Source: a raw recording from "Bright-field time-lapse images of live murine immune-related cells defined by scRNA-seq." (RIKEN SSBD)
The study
The depositors filmed single live mouse cells in bright field, then isolated each with an automated cell picker and profiled it by single-cell RNA sequencing, which gave its type. One set covers three cell lines (T cell, leukemia, hematopoietic progenitor), the other primary blood mononuclear cells (CD4+ T, CD8+ T, B).

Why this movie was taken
It is one of many recordings in a collection pairing label-free images with sequencing-defined cell types; it was not chosen for any event. It shows one cell assigned to the T cell line, imaged in a mixture of the three lines (inferred from the file name). Greyscale transmitted light, Nikon Ti2-E, 20x objective, one focal plane; there is no marker, and brightness depends on optical contrast and focus. 30 frames, 1 min apart, 0 to 29 min. The crop is 32 x 32 µm, enlarged 4x (0.08 µm per pixel as shown; original 0.32), with fixed contrast. It appears re-centred on the cell in each frame, so travel cannot be read. No treatment is recorded; medium, temperature and substrate are unknown.

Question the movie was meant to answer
What do the outline, size and internal texture of a live T-line cell look like, and do they change over 29 minutes?

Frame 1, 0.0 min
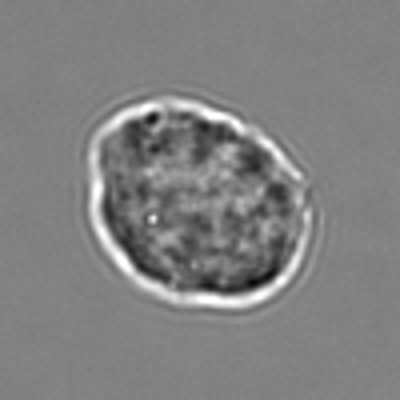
This is a single live cell from a mouse T cell line, a lymphoid cell that grows in suspension. An actin cortex under its plasma membrane, tensed by myosin, holds such a cell near-round; local changes in cortical tension or actin assembly let it ruffle, bleb or polarise. Inside, a large nucleus usually fills most of the volume, leaving a thin layer of cytoplasm for mitochondria, vesicles and lipid droplets. Nothing is labelled, so contrast comes from refractive index and focus. The recording asks whether this cell's outline, size and texture hold steady over 29 minutes, in a cell later typed by its RNA.

The cell now looks intact and unpolarised: a nearly continuous, sharp boundary encloses a blunt oval about 19.5 by 15.5 µm, measured to the outside of its optical rim, with no tail or broad lamella. The membrane itself lies a little further in. Resting T cells are far smaller: naive human ones average about 209 µm³, roughly 7 µm across, and nearly triple in volume on activation [PMC10225623]. This size therefore fits a growing, cycling line cell, probably a large one, though its cycle stage cannot be read. The cortex is gently angular, and the edge weakens at one blunt corner, perhaps a small protrusion or a patch out of focus. The interior is coarsely mottled with no clear nuclear border. One compact refractile granule, probably a lipid droplet or vesicle, and a few dark bodies near the membrane are landmarks for following internal movement.

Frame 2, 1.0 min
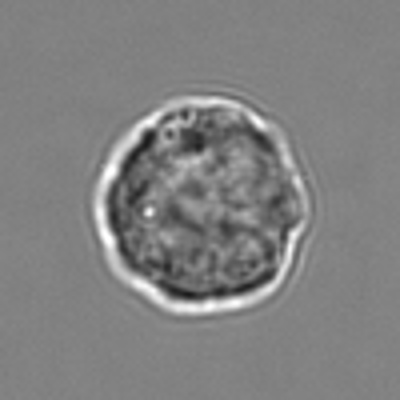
The cell has rounded up within a minute: the oval of about 19.5 by 15.5 µm has become nearly circular, about 17.5 by 16.5 µm, and the angular corner has drawn back, leaving a shallow bulge beside a small inward fold. Projected area changed by only about 1%, so this looks like redistribution of shape rather than growth or swelling. Probably actomyosin tension pulled in the projecting corner, and the fold marks where the cortex contracts or buckles locally. A slight roll of a loosely held cell could contribute by showing a different profile.

The interior is only partly rearranged. The refractile granule stays on the same flank, within about 1 µm of its earlier place, and some of the central mottling still matches after a small in-plane turn, which argues against a large roll. Small dark, ring-edged bodies, probably vesicles or droplets, now cluster beneath the membrane at one end. They may be the dark bodies seen there before, moved 2 µm or so. Streaks and patches have appeared elsewhere, from organelle movement, tilt or a focus shift. The intact boundary gives no sign of lysis.

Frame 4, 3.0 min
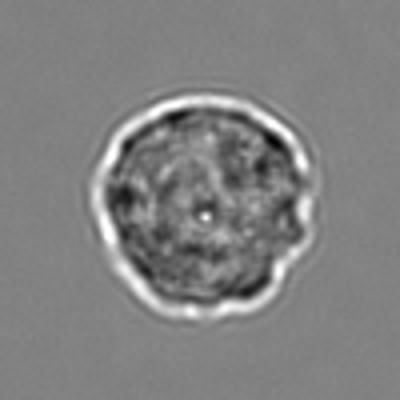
The cell keeps remodelling its surface without settling on a front or rear. At 2 min it took a broad-based, dome-like shape with notched shoulders and no fold at the earlier site. By 3 min it is near-round again, with a blunt lobe beside a deeper cleft on the flank that was folded at 1 min. Actomyosin probably pinches the cortex at the cleft while the neighbouring patch yields outward, but the gap at 2 min means this may be a new fold. The cell now spans about 18.5 by 18 µm, and its projected area rose by some 7–9% in the last minute. A lobe pushed out, slight flattening or a change of tilt could each do that without any gain in volume.

If it is the same body, the refractile granule shifted about 4.5 µm from the flank to the centre between 1 and 2 min, blurring into a ring, then sharpened nearly in place. Motor transport could cover that distance, but the blur shows a change in depth relative to focus. With the small dark bodies also gone from under the membrane by 3 min, partial rolling of the cell, perhaps with cytoplasmic flow, is at least as likely. A faint internal arch could be nuclear edge, but remains uncertain.

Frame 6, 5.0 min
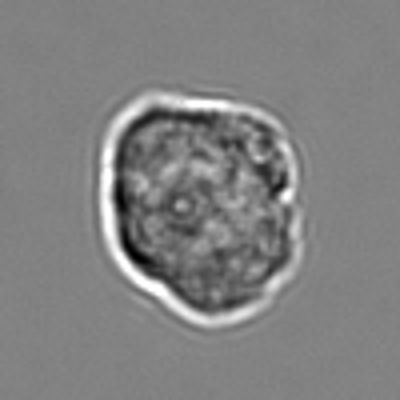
The cell is still remodelling its cortex and has now lengthened slightly, to about 19 by 16 µm from a near-circle. The projected area has not grown, so material is being redistributed rather than added. The deep cleft eased into a shallow concavity beside a blunt corner by 4 min. By 5 min that corner had flattened, while a small notch lay on the same flank and a shallow waist opposite set off a blunt end. Probably myosin relaxes at one patch and tightens at another. No lasting front has formed, and lobes changing on a one-minute scale suit an unattached or weakly attached cell.

The refractile granule, if the same body, moved about 3 µm within the cell and blurred into a ring, then came partly back by 5 min, still defocused. This non-directed excursion favours rocking or rolling over sustained motor transport. A ring-edged body nearly 2 µm wide now sits near the notch. It could be a vacuole or a surface fold; one plane cannot decide.

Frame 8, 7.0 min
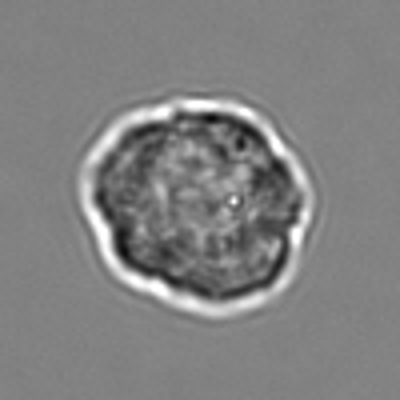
The cell passes through a smoother, rounder state and then crumples its cortex again, so its surface activity cycles rather than building toward a polarised shape. By 6 min the waist and notch of 5 min had largely eased, with only a faint, soft-edged bulge at one shoulder. The interior texture stayed largely in register over that minute, so this smoothing belongs to the cortex and not to a roll of the cell. By 7 min several shallow indentations scallop the boundary, and one flank folds inward beside a dark streak. Several patches of cortex are probably contracting or buckling at once, with no dominant front. The cell now spans about 19 by 17 µm and its widest direction has changed. Its projected area is only 2–3% larger, which flattening or rolling could explain, so it does not establish growth.

The refractile granule, if the same body, shifted about 1 µm and then 3 µm across the cell, sharpening into focus. Together with the new interior texture at 7 min, this suits partial rolling in the second minute, though cytoplasmic flow or transport could contribute. The ring-edged body was not recognisable by 6 min, which weakens the case for a stable vacuole. The small dark spot in that region at 7 min cannot be matched to it.

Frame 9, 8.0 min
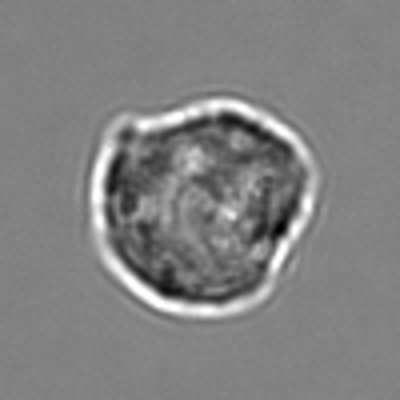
The cell trades its many shallow scallops for fewer, larger deformations, so cortical activity is now concentrated at a few sites. The flank folded at 7 min has broadened into a flattened, slightly concave face with a dark patch beside it, while much of the far side has smoothed into an even arc. A new blunt corner, about 2 µm across, projects beside another flattened stretch. Probably actomyosin tightens the flat stretches while the corner yields or actin pushes it out. Its weak edge fits a small bleb or ruffle lying partly out of focus. The cell spans about 18.5 by 17.5 µm, and its projected area is unchanged, so the cortex is reshaping a body of constant profile.

The refractile granule, if the same body, shifted only about 1 µm and became dimmer and elongated, perhaps by defocus or overlap with a neighbour. This small shift argues against a large roll this minute, although the texture changed and the small dark spot was lost. A faint central arc might be nuclear structure, but could equally be a membrane fold.

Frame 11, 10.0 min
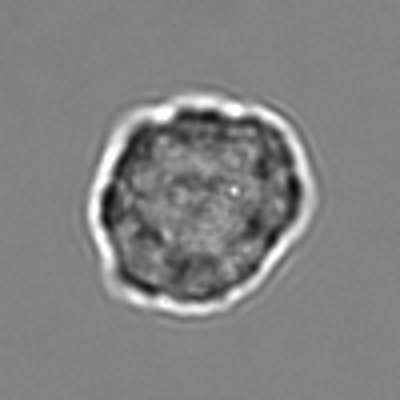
The cell pinches its cortex hard at one site and then releases it within about a minute. The flank that was slightly concave at 8 min folded into a sharp cleft by 9 min, with a shallow indentation nearly opposite, giving a brief waist. By 10 min the cleft had opened into a nearly straight face. The coarse interior texture stayed in register through both minutes with almost no turn, so the cell did not roll much and the cleft was a real deformation of the cortex. Its reversal argues against cytokinesis, whose furrow would normally keep ingressing; a transient patch of actomyosin contraction, or buckling of slack membrane, is more likely. The blunt corner of 8 min also flattened, while small scallops and a new blunt corner formed elsewhere. The cell now spans about 19.5 by 17 µm, slightly more elongated, with projected area steady, so there is still no sustained growth or lasting front.

The refractile granule, if the same body, was not distinct at 9 min and is now a sharp point about 2 µm from its 8 min position, implying a change in depth. A finer, more even central zone, with darker patches around it, may be nucleus within peripheral cytoplasm, but no envelope is resolved.

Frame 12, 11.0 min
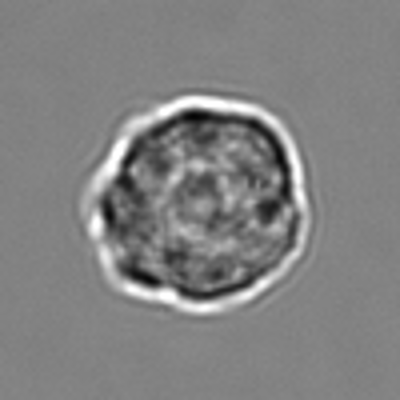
The cell moves its cortical deformations to new sites again while rounding slightly to about 18.5 by 17 µm, so the surface remodels without measurable growth or a lasting front. The straight face left by the 9 min cleft has bowed outward, and the scallops on the adjoining end have merged into a smoother contour. A blunt, weak-edged bulge now projects on the opposite flank, beside a flattened stretch, while a shallow notch nearby persists from 10 min. Probably tension relaxed along the first face as the cortex yielded or extended at the bulge; a small bleb, a ruffle or a tilted profile would look alike.

The refractile granule is no longer distinct, most likely out of focus. A dark body about 2 µm wide near the rounded flank may be the patch seen there at 10 min, shifted roughly 1.5 µm. The even central zone has given way to a coarse, ring-like pattern 4–5 µm across, small for a blast's whole nucleus. It could be a nucleolar region or overlapping organelles, so the earlier nuclear reading is weaker.

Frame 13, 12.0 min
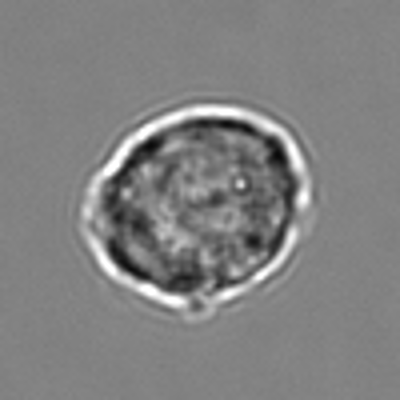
The cell smooths most of its cortex and yields outward at a few small sites. The shallow notch has gone, and about 2 µm from its place a ring-edged knob roughly 2.5 µm wide projects about 1 µm beyond the membrane. It is probably a bleb, where membrane lifts off or bulges through weak cortex under internal pressure, though a small ruffle or fold seen end-on is possible. The flank bulge of 11 min remains as a blunt, weak-edged corner, and another faint bulge interrupts the opposite edge. The body between them is now a smoother oval, about 18.5 by 15.5 µm without the knob. Its projected area fell by about 7% in the minute, too fast for a loss of cell mass; the cell probably stood taller or tilted, although slight water loss cannot be excluded. There is no single front.

A sharp refractile granule is distinct again, within 1 µm of its 10 min place, supporting defocus rather than loss at 11 min if it is the same body. A smaller dark body lies about 3 µm from the earlier one and may be it. The ring-like central pattern has dissolved into finer mottling, weakening the nucleolar reading; rolling or a depth change could explain all three.

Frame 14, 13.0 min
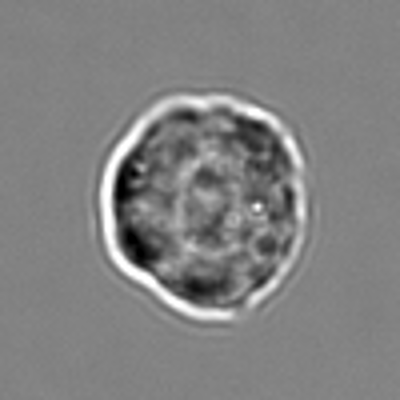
The cell retracts or reabsorbs the knob of 12 min within a minute and shifts its long axis nearly a quarter turn, spanning about 18 by 16.5 µm. A bleb would resorb as actomyosin rebuilds beneath its membrane, so the knob's disappearance fits that reading, although rolling could hide it. The blunt flank corner has become an even arc, while a small notch and a shallow concavity indent other sites. A short weak stretch of edge about 3.5 µm from the knob's site is probably a tilted or defocused fold; preserved internal contrast argues against rupture.

The granule, if the same body, moved about 2 µm within the cell, while the dark body beside it moved only about 0.5 µm and gained a clear rim. Such unequal shifts suit depth-dependent rolling or local organelle movement better than rigid in-plane rotation. An incomplete oval, about 5 by 8 µm, now outlines the centre. It could be a nuclear edge or lobe, or a ring of organelles.

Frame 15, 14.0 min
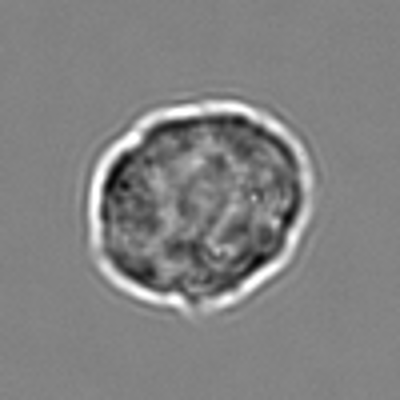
The cell redistributes its shape again: its long axis swings nearly a quarter turn while its span stays about 18 by 16.5 µm. The refractile granule and the dark body beside it, if the same bodies, each shifted only about 1 µm, so the cell body did not rotate in plane by that much. More likely, cortical tension eased across one width and tightened across the other, though a small tilt may contribute.

The cortex also indents at new places. The concavity of 13 min has filled into an even arc, a small step now marks one shoulder, and a narrow cleft with a faint point beside it interrupts the edge about 4 µm from the earlier weak stretch. This is probably a fold or tiny ruffle partly out of focus, since internal contrast persists.

The central oval has broken up, which weakens its reading as a nuclear edge. A straight streak about 3.5 µm long and fine arcs near the cleft may be a mitochondrion or surface folds.

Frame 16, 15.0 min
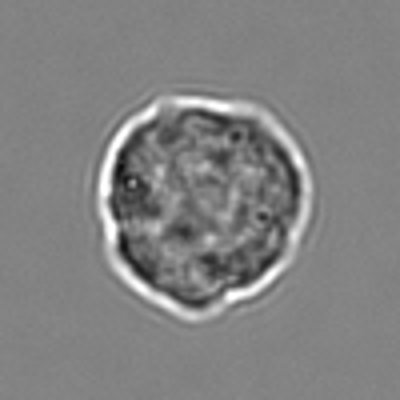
The cell reverses the deformation at its newest cleft: within a minute this cortex has gone from an interrupted notch to a continuous blunt corner. That supports a fold or small ruffle over a membrane break. Probably local contraction eased and internal pressure or actin pushed the patch outward, while a new step formed about 3 µm along. The interior texture stays largely in register over this minute, so these changes are cortical and any roll was small. The shoulder step has smoothed, a weak-edged corner projects about 3.5 µm from it, and another flank is shallowly indented. The long axis now runs toward the blunt corner, and the cell spans about 18 by 17 µm.

Two bodies on opposite flanks seem to have swapped contrast nearly in place. The sharp granule is replaced by a dark, rimmed point within 2 µm, while a dark spot about 10 µm away becomes a bright, dark-ringed one. If these are the same bodies, a slight tilt moving the flanks oppositely through focus explains this better than transport across the cell. The single "refractile granule" followed earlier may therefore have been several bodies.

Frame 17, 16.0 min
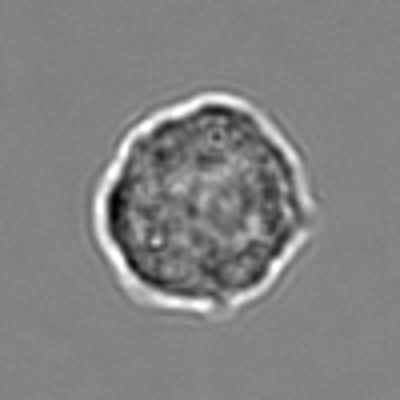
The cell pushes out a new angular corner on the flank opposite its dark, smooth edge, while the rest of its cortex changes shape around a nearly constant span of about 18 by 17 µm. The corner forms roughly 2 µm from a weak stretch of edge at 15 min. Its outline is interrupted at the tip, with a second contour running just inside, which fits a small ruffle or fold tilted out of focus. Local actin assembly, or pressure against weak cortex, could drive it. Another narrow break interrupts the edge near the earlier blunt corner, which has flattened. The interior keeps its internal contrast, so neither gap suggests lysis. Elsewhere the weak-edged corner has become shallow scallops, and the indented flank has filled into an even arc.

If they are the same bodies, the bright granule moved about 5 µm around the periphery and one dark, rimmed body about 1.5 µm in the same rotational sense. Such unequal shifts favour rolling combined with local movement over rigid in-plane rotation. The other rimmed body is no longer distinct, and no nuclear edge is resolved.

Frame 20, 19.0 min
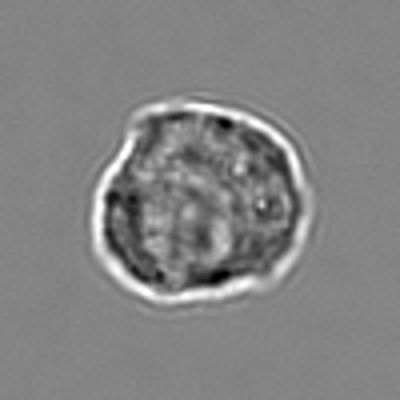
The cell takes back its angular corner within a minute and then folds its cortex on two roughly opposite flanks. By 17 min both edge breaks had closed into a smooth arc, supporting a ruffle or fold over rupture, while a dark-edged fold formed on the scalloped flank. By 18 min that fold had eased into a blunt corner, and a weak-edged notch appeared opposite. Now the corner overhangs a concave flank, and a shallow concavity with a dark patch beneath it indents the far side. Actomyosin probably tightens these patches while neighbouring cortex yields. The span, about 18 by 16.5 µm, shows no growth.

Two refractile granules can be followed with fair confidence from 17 min. Relative to the cell's centre they shifted together by a little over 1 µm, then by 2–3 µm in a different direction, while their spacing fell from about 5.5 to 3.5 µm. Shared motion with foreshortening fits rocking or rolling better than independent transport. A rounded central domain roughly 7 µm across now has a curved border, modestly reviving the nuclear reading.

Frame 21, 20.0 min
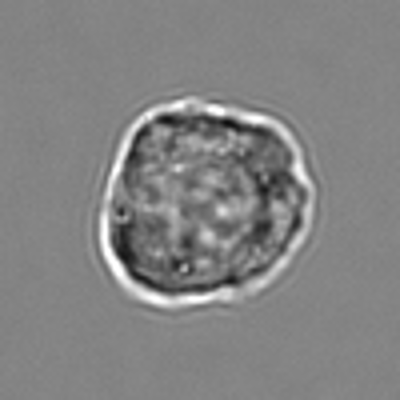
The cell releases both of its opposing cortical folds within a minute and deforms at new places instead. The overhanging corner and its concave flank have merged into one smooth arc, and the far concavity has filled out as the dark patch beneath it thinned to a narrow rim. Probably actomyosin tension eased at both sites and internal pressure pushed the cortex back out. A low bump about 1 µm wide now interrupts one edge, and a small step sets off a blunt corner on another flank; either could be a tiny bleb or ruffle. At about 18 by 16.5 µm, the cell keeps its mild oval shape and its area, so the folds were released locally without a change in its overall form.

The granule pair is no longer secure: one faint point lies about 2 µm from the lower member, while sharp points now appear near two dark bodies on other flanks. These contrast changes fit tilt through focus better than fast transport. Dark patches edge a mottled centre about 8–9 µm across, compatible with a nucleus, but its border is incomplete.

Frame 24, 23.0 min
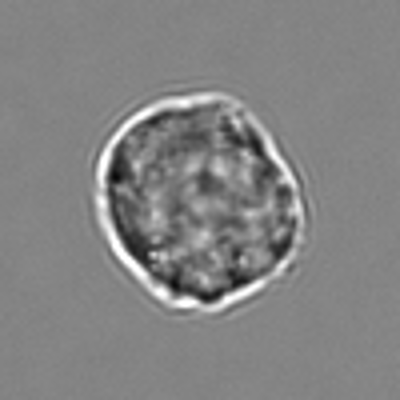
The cell throws its cortex into several lobes and takes them back within a minute each, still without a lasting front. By 21 min a blunt, double-contoured knob and a second lobe flanked a notch on one end, and a smaller lobe stood out at another corner. By 22 min that end had smoothed to an arc, while a side flank became ragged and weak-edged. That flank is now sealed and even, and a new corner with a faint tip projects beside a flattened face. Probably blebs or ruffles are pushed out and then pulled in by actomyosin; repeated recovery argues against rupture. The span is about 17.5 by 15.5 µm, so there is no growth.

Two granules on different flanks first moved together by about 2 µm, keeping their 6.5 µm spacing, which suits bulk rocking better than independent transport. Only one was sharp by 22 min; its identity, and its link to the cluster of points now near that flank, are uncertain. The mottled centre still shows no complete nuclear border.

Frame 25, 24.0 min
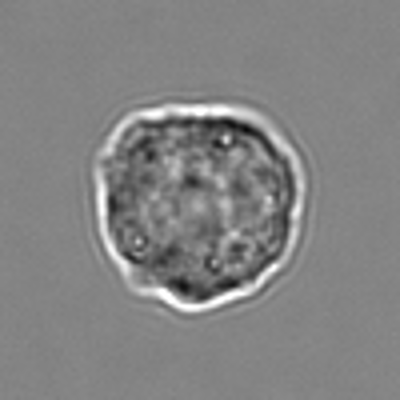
The cell takes back its corner within a minute and lets other patches yield, so its cortical remodelling still produces no lasting front. The corner with the faint tip has become a broad arc, and the flattened face beside it has bowed outward over a continuous dark rim. Probably local contraction eased there and internal pressure refilled the cortex. A weak-edged lobe now projects on a roughly opposite flank, separated by a shallow notch from a blunt end. It could be a small bleb or a ruffle partly out of focus. A small step and shallow scallops mark other edges. At about 17 µm both ways, the cell is rounder, with no sign of growth.

The point cluster has given way to one ringed granule about 1.5 µm away. If matched correctly, that granule, a second one and a dark central patch all shifted toward the same flank by 1–2 µm, which suits bulk rocking better than independent transport. A third sharp granule lies beneath the rounded face, perhaps tilted into focus. The mottled centre remains unbordered.

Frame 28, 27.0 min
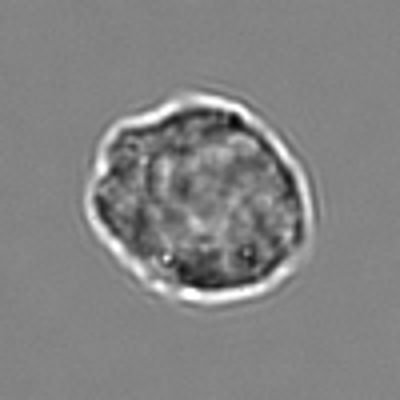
The cell elongates and holds one blunt end for longer than its earlier lobes lasted, although it forms no broad lamella or tail. By 25 min the weak-edged lobe had merged into a smooth oblique flank, which stays fairly straight. One end then tapers by 26 min and remains at 27 min, now split by a notch. The cell spans about 18.5–19 by 16 µm, mainly a redistribution of shape, and its long axis changes little over the three minutes. Probably cortical tension holds the flanks while the end yields; this could be transient weak polarity. A tilted profile is possible, but the interior texture stays partly in register from 26 to 27 min, so the cell was not rolling much while it held this end. Edge breaks seen elsewhere at 25 min have closed, against rupture.

Two granules shifted together by about 2 µm in the first minute; only one was distinct at 26 min, but a matching pair has returned with nearly the original 6.4 µm spacing. If they are the same, this favours bulk rocking over independent transport. A dark line now partly separates the tapered end from a mottled domain about 9 µm across, compatible with an off-centre nucleus, but not a complete envelope.

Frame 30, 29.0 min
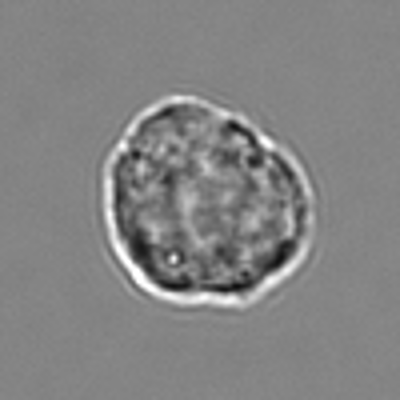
The cell gives up its tapered end but stays mildly oval, so the end was not the start of a stable front, although the elongation outlasts it. By 28 min that notched end had filled into a smooth curve, while the opposite flank became ragged and weak-edged. By 29 min that flank is a continuous, faint arc, again favouring a ruffle or fold over rupture. New indentations, two with dark material just inside, now mark both shoulders, and a small corner edges a flattened face. Probably actomyosin tightens these patches as neighbouring cortex yields. The span is about 18 by 16 µm, and the long axis has swung only about 30–40° since 26 min, so the overall oval is steadier than the small folds on it.

One refractile granule, if the same, stayed within about 1 µm while its partner was lost from view; this suits a tilt through focus. The interior texture held partly in register to 28 min but not to 29 min. The mottled centre still lacks a nuclear border.

Over 29 minutes, then, the cell stays intact and shows no sustained growth, its projected area varying within about 14%, while outline and texture change minute by minute, the texture partly through rolling and focus. Neither division nor lysis is seen.

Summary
A suspension-growing T-line cell holds its shape through an actomyosin cortex under the plasma membrane. Local tightening folds the surface, and local yielding or actin assembly probably pushes it out. Here the cell began as a blunt oval of about 19.5 by 15.5 µm (0 min) and rounded within a minute. It then kept remodelling: scallops at 7 min gave way to a flattened face and corner at 8 min, a cleft at 9 min opened by 10 min, and a knob at 12 min had gone by 13 min. Opposing folds at 19 min had released by 20 min. A tapered end at 26–27 min was gone by 28 min, but the cell stayed mildly oval, along a slowly turning axis, from 25 to 29 min. No stable front or tail formed. Apparent edge breaks closed repeatedly, which argues against rupture. Refractile granules, probably droplets or vesicles, shifted and changed focus, partly because the cell rocked or rolled. Neither division nor lysis was seen.

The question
Partly answered. The outline is clear: near-round to blunt oval, with small folds and lobes that change minute by minute (0, 8, 13, 20 and 29 min). Size is fairly stable, with spans of about 15.5–19.5 µm to the outer rim and no sustained growth, although one plane gives projected area rather than volume. The texture is coarsely mottled with a few refractile granules. In 8 of 29 one-minute steps it stays in register better than chance, including 5–6, 8–11, 14–15 and 26–28 min; in the rest it matches no better than unrelated times, and organelle movement cannot be separated from rolling or focus. Central ovals or domains at 13, 19 and 27 min never resolve into a complete nuclear border. One cell cannot show what is typical of the T line: three other T-line cells from the collection were all smaller, with 47–72% of this cell's projected area, so this one is probably large for its type.

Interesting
1. Small cortical deformations usually reverse within a minute or two and reappear elsewhere, while the overall oval can last several minutes (25–29 min). At 5–6 and 8–10 min the interior stayed in place as the cortex smoothed, folded or opened, so those changes were not just the cell rolling. This could mean short-lived actomyosin contractions without stable polarity. I am confident of the reversals, but not of the mechanism or true lifetimes. Imaging F-actin and myosin every few seconds, with and without a myosin or Arp2/3 inhibitor, would separate blebs, ruffles and folds.

2. Granule pairs sometimes shift together (17–19, 20–21 and 24–25 min), by about 1–3 µm relative to the cell's centre, and in these same minutes the interior texture loses register. This suggests that the cell body rocks out of plane on weak contacts. I am moderately sure, because identities were often lost. Tracking labelled granules and nucleus in 3D, in free and gently immobilised cells, would test this.

3. The projected outline is not steadily shrinking. It widened by about 7–9% between 2 and 3 min, stayed large until 11 min, fell by about 7% at 12 min, partly recovered, and from 17 min settled about 2% below its starting value, with a fainter rim late on. This could reflect flattening and rounding up, tilt, focus drift or slight volume change. Confidence in the area steps is fair, but in their cause low. Volume measurements with focus held and many cells under recorded conditions would decide.

